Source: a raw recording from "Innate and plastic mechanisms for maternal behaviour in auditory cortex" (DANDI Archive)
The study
Pup mice away from the nest emit ultrasonic distress calls, and virgin females can learn to retrieve them while co-housed with a mother and litter. The authors imaged calcium in excitatory or inhibitory auditory cortex neurons of female mice while playing tones, recorded pup calls, and calls morphed faster or slower.

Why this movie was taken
It is a baseline recording, before co-housing, from a C57BL/6 virgin female also imaged at later stages. Prototypical pup calls (with the most common interval between syllables; the session name lists 71b, j6a and 61f) were played, but sound times are not stored. In vivo two-photon imaging, one grey panel; a calcium indicator (type not given) in excitatory neurons brightens as calcium rises with firing. The clip runs 0 to 59.14 s, about 0.26 s per frame, from raw frames 938-1171 of 1220. Each frame is a running mean of 3 (0.8 s), lightly smoothed, which blurs fast events. Contrast is fixed; motion and bleaching are not corrected, so tissue shifts can change brightness. Scale is unknown; the picture may be rotated or mirrored.

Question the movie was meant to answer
Which excitatory neurons, if any, change calcium while pup calls are played to a pup-naive female, and when?

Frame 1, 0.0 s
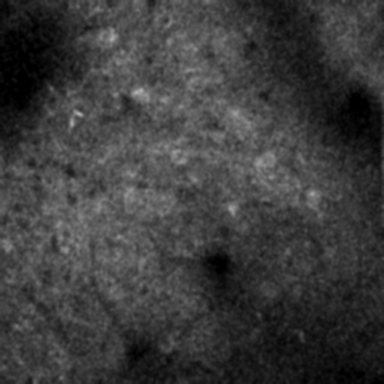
Excitatory neurons of the auditory cortex, seen here in a living, pup-naive female, carry a calcium indicator through their cell bodies and processes. When such a cell spikes, voltage-gated channels admit calcium. The indicator brightens within a fraction of a second, then fades more slowly as pumps and exchangers clear the ion. Tangled dendrites and axons, the neuropil, add a diffuse glow that partly reflects local and incoming activity. In other auditory cortex work, excitatory responses to sound are sparse and vary between trials, partly because inhibitory neurons restrain them. Playing prototypical pup calls asks which cells respond before maternal experience.

At this moment most of the population appears to sit at low somatic calcium: neuropil fluorescence dominates, and only a few compact, probable somata rise above it, some with a dimmer centre, as expected when the indicator is excluded from the nucleus. A single frame cannot separate recent firing from strong expression in these cells. The broad dark bands and patches are probably blood vessels, or their shadows, where labelled tissue is absent or light is absorbed; the small dark spots may be unlabelled cells or nuclei. The short, sharply bright bent segment is probably a neurite or a bright deposit.

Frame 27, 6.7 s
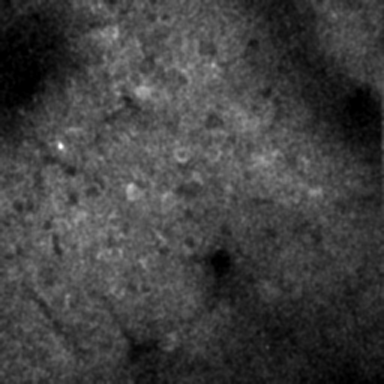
One excitatory neuron left of the tissue centre makes the clearest calcium rise so far, and it is brief. Its soma lifts out of the diffuse neuropil from 1.3 s, peaks near 1.8 s, then loses most of the gain by 2.6 s, leaving a faint but distinct body through 6.7 s. A short burst of spikes followed by calcium clearance fits this. A small bright element farther to its left rises and falls over the same second, so the two may have shared an input.

The focal plane has probably shifted a little too. Nearby neurons resolve into rings around dark nuclei, dark unlabelled gaps sharpen, and a probable soma left of the cortex's rightmost bright cell has gone by 1.0 s. Such mixed gains and losses fit cells entering and leaving focus. The neuron beside the small dark gap stays fairly steady, so there is no sign of a population-wide response.

The bent segment vanished within a second, so a fixed deposit now looks less likely, unless it left focus. A point near the branch of the central vessel, at 0.5–1.0 s, and the tiny intense spot at 6.7 s are equally brief, perhaps neurites, and cannot be called somatic responses.

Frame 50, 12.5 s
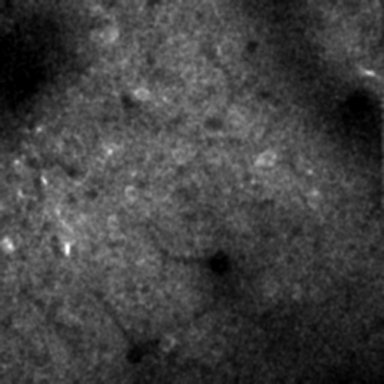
Calcium signals now appear mainly in small neurites rather than across the population of somata. Several compact points and short segments light up together at 8.2–9.0 s, mostly in the left half of the tissue, and a compact element in the upper tissue, near the broad dark band, joins them and stays bright to about 10.2 s. One left-side point stays bright past 12 s. Two others weaken or disappear, then return in the same places by 11.5–12.5 s. This recurrence favours fixed dendrites or axons over moving particles. Their shared onset could reflect spikes spreading through one arbor, or common input to several cells, but slight focal shifts could also expose bright processes.

The earlier candidate soma is back to a faint ring, as expected once calcium is cleared. A compact, probable soma at the left tissue edge appears by 10.5 s, dims, then brightens again at 12.5 s, making it a new but uncertain candidate. The small element that rose with the first neuron at 1.8 s also starts to brighten, at about 12.3 s. Without sound times, none of this can be assigned to a pup call.

The 6.7 s point lengthened into a short process at 7.7 s, so it was probably a neurite.

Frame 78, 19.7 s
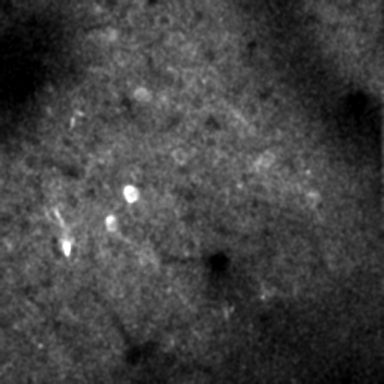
Two neighbouring excitatory neurons left of the tissue centre now fire strongly, giving the clearest somatic calcium rise so far. Both were faint rings at 12.5 s and stayed weak through 18.4 s. They climb together from about 18.7 s and are bright, nearly filled bodies by 19.7 s. Their positions hold and most other somata do not brighten with them, so refocusing explains this poorly. The neuropil gains only a few per cent, which could be local axons and dendrites joining or glow from the active cells. Bursts of spikes probably loaded each soma with calcium. The filled centres probably reflect glow from surrounding cytoplasm, or some indicator in the nucleus.

A spindle-shaped element nearby, with a process leading away, joins them in the same half second. It was bright at 13.8 s and mostly dark again by 16–17 s, so what I grouped with the neurites may be a small soma with its dendrite, firing repeatedly. The candidate at the left tissue edge peaked at about the same time, 13.8 s, then faded by 16–17 s and stays dim.

The bent neurite of the opening second returns in the same place by 19.5 s, as a fixed process would.

The close timing suggests shared input, possibly a pup call, but spontaneous activity would look the same.

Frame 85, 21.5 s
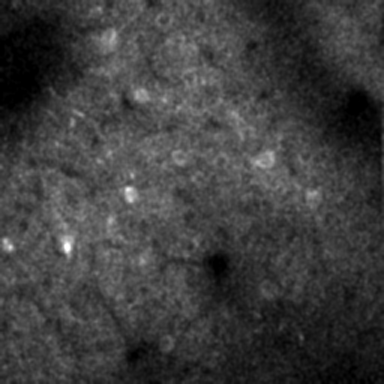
The two active excitatory neurons are now past their peak and probably clearing calcium through pumps and exchangers. Both are bright until about 20.2 s. The smaller one is close to a faint patch by 21.0 s, while its larger neighbour fades more slowly and still stands out at 21.5 s. The larger cell may have loaded more calcium or fired longer. The spindle-shaped cell's process fades into the neuropil by about 21.0 s, but its body stays bright. Thin processes can clear calcium faster because they have more membrane for their volume.

A focal shift probably adds to these losses. From about 21.0 s, rings sharpen around dark nuclei far from the active group, including the large soma right of centre, so that cell's gain is not clear evidence of firing.

The left-edge candidate brightens again by 20.5 s, then dims slightly by 21.5 s. It is probably active after the others, though refocusing remains possible. This staggered timing argues against one synchronous response.

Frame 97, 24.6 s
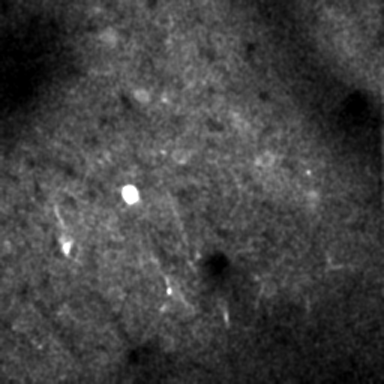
The larger of the two active excitatory neurons fires again, far more strongly than before. Its calcium drained to a faint body by about 23.0 s and recovered only slightly by 24.1 s. Within the next half second the soma fills to the display limit, so its true peak is hidden. A dense spike burst is the likeliest cause, since the cell stays in place while most somata do not brighten.

The spindle-shaped cell, which had also dimmed, recovers at the same moment along with its process. Thin neurites, one with an intense bead, appear near the central dark vessel. They could be processes of firing cells, but none visibly joins the bright soma. A focal shift probably contributes, because the fine dark branch beside that vessel and the lowest ringed soma fade together.

The smaller neighbour stays quiet and the left-edge candidate has dimmed, so the earlier pairing does not repeat. Shared input to a few cells is plausible, whether call-driven or spontaneous.

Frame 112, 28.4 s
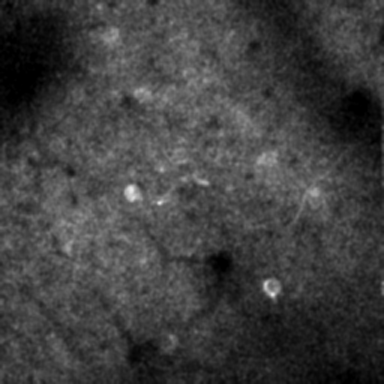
The larger active neuron is now clearing the calcium from its strong burst. Its soma is at the display limit throughout until about 26 s. The limit area then shrinks inward, with the centre still bright at 27.6 s, and the body is clearly dimmer but distinct by 28.4 s. This slow decline suggests a large calcium load, perhaps prolonged by continued spiking. The spindle-shaped cell fades from about 25.6 s and is a faint patch by 28.4 s, losing its process along the way. The beaded neurite fades by 27.1 s; a separate point, bright from 24.8 s, is nearly gone by 27.9 s. Several short neurites light briefly together around 26.1–26.6 s.

A different excitatory neuron, beside the central vessel on the side away from this group, becomes a bright ring around a dark nucleus by 28.4 s. It was barely visible at 27.6 s, so it has probably fired. A small object cut off by the tissue edge and a process passing the rightmost cell begin to brighten with it, which could mean shared timing. However, the tissue shifts slightly at the same moment, and short neurites appear near the fading soma. Refocusing therefore contributes, and could explain part of the ring's gain. Activity still looks sparse and staggered, with no population-wide rise.

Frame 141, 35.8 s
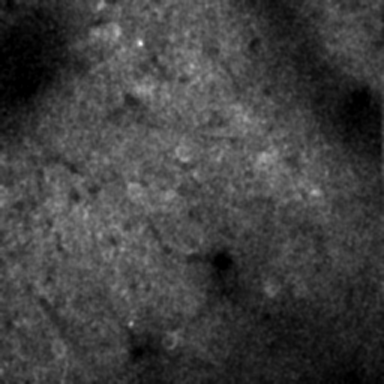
The excitatory neuron beside the central vessel completes a clear calcium transient, which settles the doubt about its ring at 28.4 s: refocusing alone cannot explain it. Its soma reaches the display limit by 29.0 s, loses half its gain by about 31.2 s, and dims steadily in place to a faint ring by 33.3–34.6 s and a weak patch now. A spike burst followed by calcium extrusion fits this fast rise and slower fall. A small object cut off by the nearby tissue edge rises and falls almost in step, peaking at 29.2 s, so another cell was probably active with it. A long, thin process running past the rightmost cell also brightens at 28.7–29.4 s and is gone by 30 s. It may be an active dendrite or axon, though the tissue moved slightly as it appeared.

The larger neuron in the left group keeps clearing calcium, falling to a faint body by about 31 s without firing strongly again. Once below the display limit, the two cells decline at similar rates, so they probably clear calcium in much the same way.

Brief points flash in different places from 31.7 s, probably neurites, while most somata stay quiet. Strong firing thus passed from one group to another, then subsided; no call can be linked to it.

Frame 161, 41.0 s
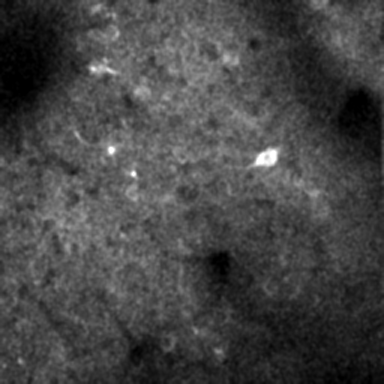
Several excitatory neurons start firing almost together, led by the large soma right of the tissue centre. It stays a faint patch or ring through 40.4 s, is a bright ring around a dark nucleus at 40.7 s, and reaches the display limit by 41.0 s. A tapering process toward the tissue centre brightens with it, probably a dendrite loaded by spikes spreading back from the soma. At 21.5 s its gain was ambiguous; this one is far too large for refocusing alone. Near the upper-left dark region, a body with a tapering process starts within the same half second, and a neuron above the tissue centre begins to brighten at 41.0 s.

The neuropil joins in. Its glow climbs by about 13% between 40.4 and 41.0 s, most in the upper tissue, as expected if many local axons and dendrites become active. Out-of-focus cells or a focal shift, suggested by faint rings that blur, could add to it.

The population was quiet until about 38.4 s, apart from a brief point at 37.1–37.9 s. Neurites led the change: a compact point and short processes appear by 39.2 s, and the point persists. A second point joins with the somata.

This clustering suggests shared input, call-driven or spontaneous. The vessel-side neuron and most other somata stay faint.

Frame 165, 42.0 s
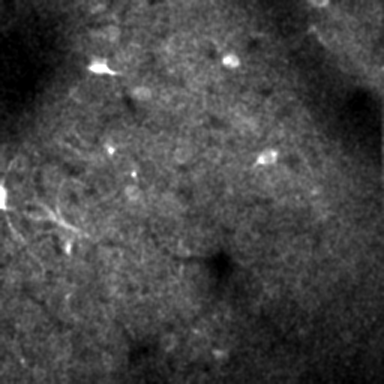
The population event widens, making this the most clustered activity so far. A soma cut off by the left tissue edge, faint until 41.0 s, is bright by 41.7 s. It lies about three soma widths from the earlier candidate on that edge, which stays dim, so it is a different cell. Thin curved processes around it and a branched tree nearby brighten over the same half second, as expected if spikes spread back into dendrites, though the tree's connection to the soma is not certain. The upper-left cell, a small soma with a tapering process, is saturated by 41.5 s. The neuron above the tissue centre rises more gradually, and the spindle-shaped cell fires again from about 41.7 s.

The right-of-centre soma peaks around 41.2 s, then dims to a ring as it clears calcium.

The neuropil glow peaks at 41.2 s, about 17% above its level before the event, across nearly all of the tissue, then eases to about 9% at 42.0 s. Many axons and dendrites were therefore probably active, beyond the few bright somata. Other rings sharpen, so refocusing contributes, especially to the fine processes. Shared input, call-driven or spontaneous, is plausible, yet only a few somata fire strongly.

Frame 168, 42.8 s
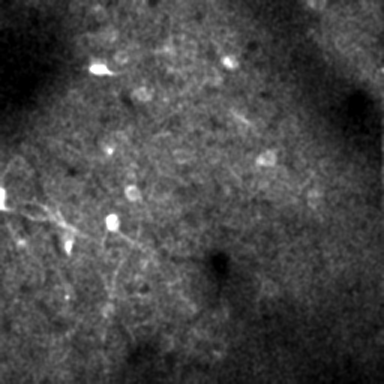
The smaller neuron of the pair that fired at 19.7 s now joins the cluster, between the branched tree and the central vessel. Its soma is indistinct at 42.0 s, a faint patch at 42.2 s and near the display limit by 42.5 s. A spike burst probably opened voltage-gated calcium channels at once; frame averaging would stretch even an abrupt onset over these frames. At least two thin processes become visible leaving its soma, probably dendrites loaded by back-propagating spikes.

Its old partner, the larger neuron of that pair, brightens more moderately as a ring, suggesting fewer spikes, although sharper focus could add to this. The spindle-shaped cell beneath the tree is near the display limit, so the trio of 19.7 s is active together again. Repeated co-activity of these neighbours suggests common input or connections. The left-edge, upper-left and above-centre neurons remain bright, while the right-of-centre soma keeps clearing calcium. Four cells started within about half a second, and the rest followed over the next second or so.

The tree's trunk passes close above the spindle-shaped cell but continues beyond it, so its owner is uncertain. Faint rings and neurites elsewhere again suggest some refocusing. Shared input, call-driven or spontaneous, could produce this sequence.

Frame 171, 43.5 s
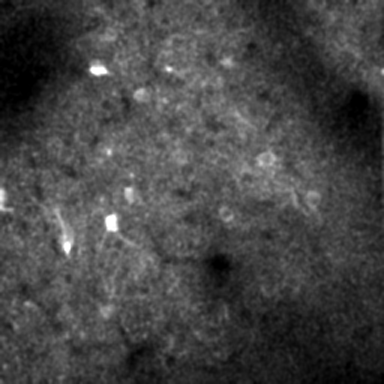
The recruited cluster is starting to break up as its neurons clear calcium at different rates, with no new soma clearly joining. The neuron above the tissue centre falls steadily from near the display limit to a faint patch within 0.8 s, suggesting few spikes and early clearance, while the right-of-centre soma continues its slow decline. The smaller neuron of the 19.7 s pair stays at the display limit, so continued firing or a large calcium load probably holds it there. The upper-left neuron remains bright, and the left-edge soma dims. The neuropil stays about 10% above its level before the event, so local axons and dendrites are probably still active.

Refocusing clearly contributes. The branched tree fades while a single process becomes traceable into the spindle-shaped cell, along the same path it took at 19.7 and 24.6 s. That process is probably the cell's apical dendrite, and the tree is more likely a separate arbor crossing nearby. A ring above the central vessel and processes beside the rightmost cell also come into view, while the larger neuron of the pair becomes a smaller filled patch. These changes cannot be read as firing.

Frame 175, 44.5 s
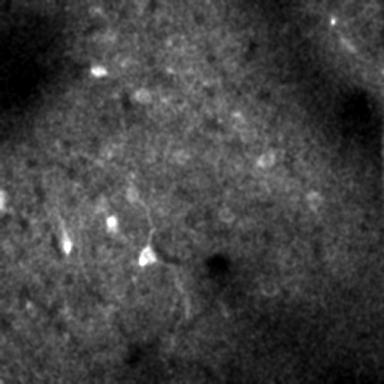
Recruitment has not ended: another excitatory neuron, between the smaller neuron of the 19.7 s pair and the central vessel, now carries high calcium. Its soma is only a diffuse patch with a small point at 44.0 s, a triangular body around a dimmer centre (probably the nucleus) by 44.3 s, and at the display limit along one side by 44.5 s. One thin process leaves its apex and another runs past the vessel. This pyramidal-like form and its filled processes suggest spikes invading the dendrites.

The smaller neuron starts to dim at 44.5 s and loses its visible dendrites, consistent with clearance that shows first in thin processes. The left-edge and upper-left cells also dim modestly. The neuropil glow swells again around 43.8–44.0 s, then drops to about 2% above its level before the event, so the wider network activity is probably ending just as this cell fires.

Focus is changing too: a point and neurite appear beyond the broad dark band, while the ring above the vessel fades. The new cell's rise is large for refocusing alone, but its exact onset is uncertain because it may have been firing before entering focus. Few somata fire strongly at any moment, even within this broader event.

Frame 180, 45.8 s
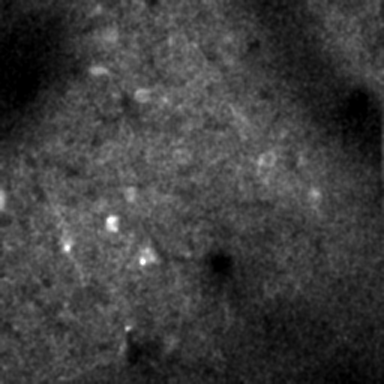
The triangular excitatory neuron passes its peak and begins clearing calcium. Its soma is brightest around 44.8 s, then falls within a second to a moderate glow. The process running past the vessel is lost by 45.1 s and the apical one shortens to a stub, fitting faster clearance in thin dendrites, though a focal shift probably hastens both losses. A small bright spot at one corner of the soma outlasts the rest. It resembles the point seen there before the cell filled, so it may be the root of another dendrite or a separate overlapping process.

The spindle-shaped cell to its left shrinks to a point, while a thin process on its opposite side appears at 45.8 s, more likely entering focus than newly active. The upper-left neuron keeps fading.

The smaller neuron of the 19.7 s pair dips at 45.1 s but is bright again by 45.6 s, so its earlier dimming was not steady clearance; renewed firing or refocusing could explain this. No new soma clearly joins, and the sequence is subsiding. The neuropil glow has fallen slightly below its level before the event, which fits the end of a shared episode.

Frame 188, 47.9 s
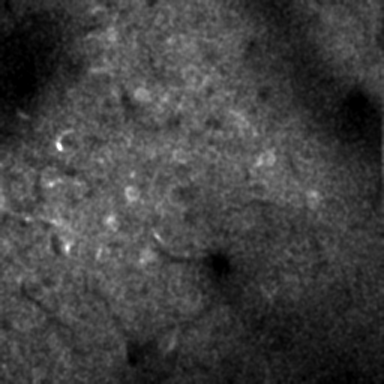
The cluster's firing has largely ended, and its neurons are clearing their calcium load. The smaller neuron of the 19.7 s pair holds near the display limit until about 46.1 s, then falls to a small, moderate patch by 47.9 s, so its recovery at 45.6 s did not start a lasting second burst. The triangular, left-edge and upper-left cells dim over the same two seconds. A change of focal plane probably exaggerates these losses: the fine dark branches beside the central vessel and in the lower left become distinct, and the larger neuron of the pair regains a dark centre without much brightening.

Bright signal now lies mainly in neurites. A curved process near the upper-left dark region appears at 47.1 s and has an intense bead by 47.6 s. It lies where the point of 6.7 s lengthened into a process and where the point of 37.1–37.9 s flashed, so this is a fixed fibre that brightens repeatedly. A short segment also brightens beside the vessel branch. Calcium entering dendrites or axons could cause this, but fibres entering focus could too. Forked processes reappear above the spindle-shaped cell from 46.9 s; they may be its dendrites or part of the tree that crosses there.

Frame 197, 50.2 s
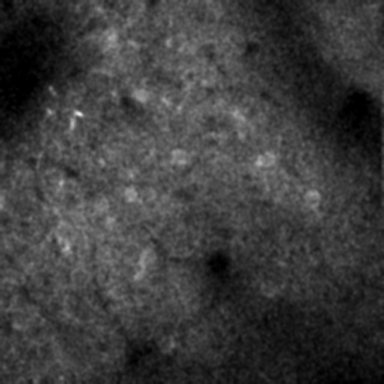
The recruited excitatory neurons continue clearing calcium, and no soma clearly starts a new burst. The smaller neuron of the 19.7 s pair fades to a faint patch by 50.2 s, and the spindle-shaped cell dims more gradually. The tree and neighbouring neurites vanish together by about 48.6 s. The focal plane is probably moving too: the dark vessel branch shortens by 49.2 s, while the rightmost cell and another near the tissue centre resolve into clearer rings. Those gains are not good evidence of firing.

The triangular neuron shows a thick process leaving the corner where the bright spot lay. It is distinct at 49.2–49.7 s, then dims. This favours the spot being a dendrite's root, though a brief dendritic calcium rise cannot be separated from a pass through focus.

The beaded process fades by about 49.2 s. The bent neurite near the upper-left dark region, seen at 0 s and again at 19.7 s, then brightens through 50.2 s with smaller segments beside it. Its return to the same place marks a fixed fibre, probably active again, although repeated passes through focus remain possible.

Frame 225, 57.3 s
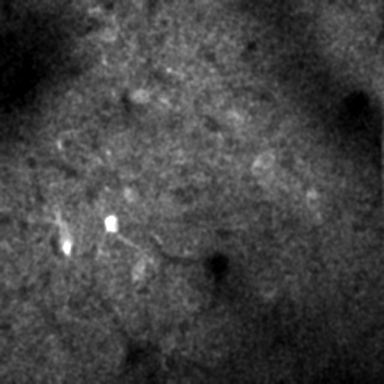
Two cells that have fired together before do so again: the smaller neuron of the 19.7 s pair and the spindle-shaped cell. Both are modest patches at 56.1 s and climb together over the next second. By 57.3 s the first fills to the display limit with two thin processes leaving its soma, and the second is nearly as bright along with its tapering process. Spike bursts that spread back into the dendrites probably load both compartments. The visible continuity of that process with the body strengthens its identity as a soma with its own apical dendrite. The larger neuron of the pair stays faint this time.

Before this, the triangular neuron brightens mainly at its dendrite-bearing corner around 53.8–55.0 s, then dims. Dendritic calcium or a focal pass could explain that. The bent neurite and its neighbours near the upper-left dark region stay bright to 52.5 s and are almost gone by 55.0 s.

Most other cluster members stay quiet, and the neuropil rises only by about a tenth between 55.8 and 57.3 s, so a small part of the group repeats with weaker network activity. Shared input is plausible, whether call-driven or spontaneous; refocusing alone is too weak an explanation for gains this large.

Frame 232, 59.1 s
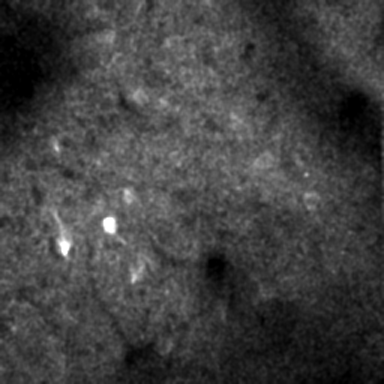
The two re-firing excitatory neurons keep their calcium high to the end of the clip, so neither has visibly begun somatic clearance. The smaller neuron of the 19.7 s pair stays at the display limit, which hides whether it is still spiking or has just passed its peak. One of its dendrites is clearest at 57.6–57.9 s and nearly lost by 58.9 s, while the other shortens to a stub by 59.1 s. Faster clearance in thin processes fits, but the focal plane is moving too: the dark vessel branch fades and the rightmost cell resolves into a ring. That shift could also explain why the spindle-shaped cell looks fuller and its apical dendrite sharper.

Near the upper-left dark region, the recurring curved process and its bead brighten by 57.9 s, then shrink to a point, a brief neurite signal or focal pass. The triangular neuron's dendrite-bearing corner gains only modestly.

Most somata remain quiet. The neuropil peaks near 57.6–57.9 s, about 7–8% above its typical level, then partly subsides, a weaker version of its rise at 41.2 s. This pup-naive female's cortex showed sparse, partly recurring somatic firing with neuropil swelling at the busiest moments, but without sound times none of it can be called a pup-call response.

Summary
Excitatory neurons admit calcium when they spike. The indicator brightens quickly, then fades as pumps and exchangers clear the ion. In this pup-naive female, most somata stayed dim while a few fired strongly, some of them repeatedly, and the neuropil brightened with the busiest moments.

A neuron left of the tissue centre rose briefly at 1.8 s, with a small spindle-shaped cell. From about 18.7 s it fired with a smaller neighbour and the spindle-shaped cell, peaking near 20 s. It surged again at 24.6 s, again with the spindle-shaped cell. The vessel-side neuron peaked near 29.2 s, in step with an object cut off by the tissue edge, and was faint by about 34 s.

The richest episode began at 40.7–41.2 s, when the right-of-centre, upper-left, above-centre and left-edge cells started within about half a second. The neuropil rose about 17% with them. The spindle-shaped cell followed from 41.7 s, the smaller neuron of the earlier pair by 42.5 s and a triangular neuron by 44.5 s. Most had cleared by 50 s. The smaller neuron and the spindle-shaped cell fired again by 57.3 s and stayed bright to the end.

Focal shifts recurred, so gains in faint rings and isolated neurites remain uncertain. The left-edge cell at 42.0 s is not the earlier candidate on that edge, which was active between 10.5 and 23 s.

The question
The movie answers this partly. It shows which excitatory neurons changed calcium: about ten, mainly at 1.8 s, 10.5–14 s, 18.7–24.6 s, 28.4–29.2 s, 40.7–44.8 s and 56.3–57.3 s. The best evidence is fast, large gains in somata that held position while most neighbours did not brighten, as in the right-of-centre soma at 41.0 s and the smaller neuron at 42.5 s.

It cannot show whether pup calls caused them. Sound times are missing, and spontaneous firing would look the same. Frame averaging blurs onsets, saturation hides peaks, and uncorrected motion can mimic weak responses. Few somata firing at once does not argue against a sound response: in awake rat auditory cortex, a sound typically drives high firing in under 5% of neurons at any instant (PMC2214813).

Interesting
1. A small local group re-fires together. The spindle-shaped cell rose with the larger neuron at 1.8, 18.7 and 24.3 s, and with the smaller one at 18.7, 42.2 and 56.3 s. Its overlap with each exceeded what shifting the traces in time produced. Its solo rise at 12.3–13.8 s shows that it can also act alone. They could share input or connections. Confidence is high for identity, because the somata sit in the same places each time, and low to moderate for coupling. Longer motion-corrected recordings with sound and silent trials could test it.

2. The 41 s episode looks like a network event rather than a few independent cells. Nearly all of the neuropil brightened within a second, with later crests at 42.5 and 43.8 s, and slow in-plane drift did not explain it. Another baseline recording of this female, with prototypical and non-prototypical calls, shows neuropil surges of about 10% together with bright cells, roughly 10 s apart for the first four. Here the spacing is irregular. A regular stimulus could pace such surges, but so could behaviour: in mouse auditory cortex, some excitatory neurons are excited and others suppressed by brief whisking, which comes with a body twitch (PMC13326863). Confidence is moderate for a network event and low for its cause. Sound times, face and pupil cameras and an activity-independent label would separate sound, movement and focus.

3. Dendrites often faded before their somata (42.8–44.5 s, 57.3–59.1 s), suggesting faster clearance in thin processes. A higher surface-to-volume ratio does speed calcium signals in spines compared with their dendrites (PMC2034355). Confidence is low to moderate, because refocusing also removes thin processes. Fast volumetric imaging of soma and dendrite together could decide.

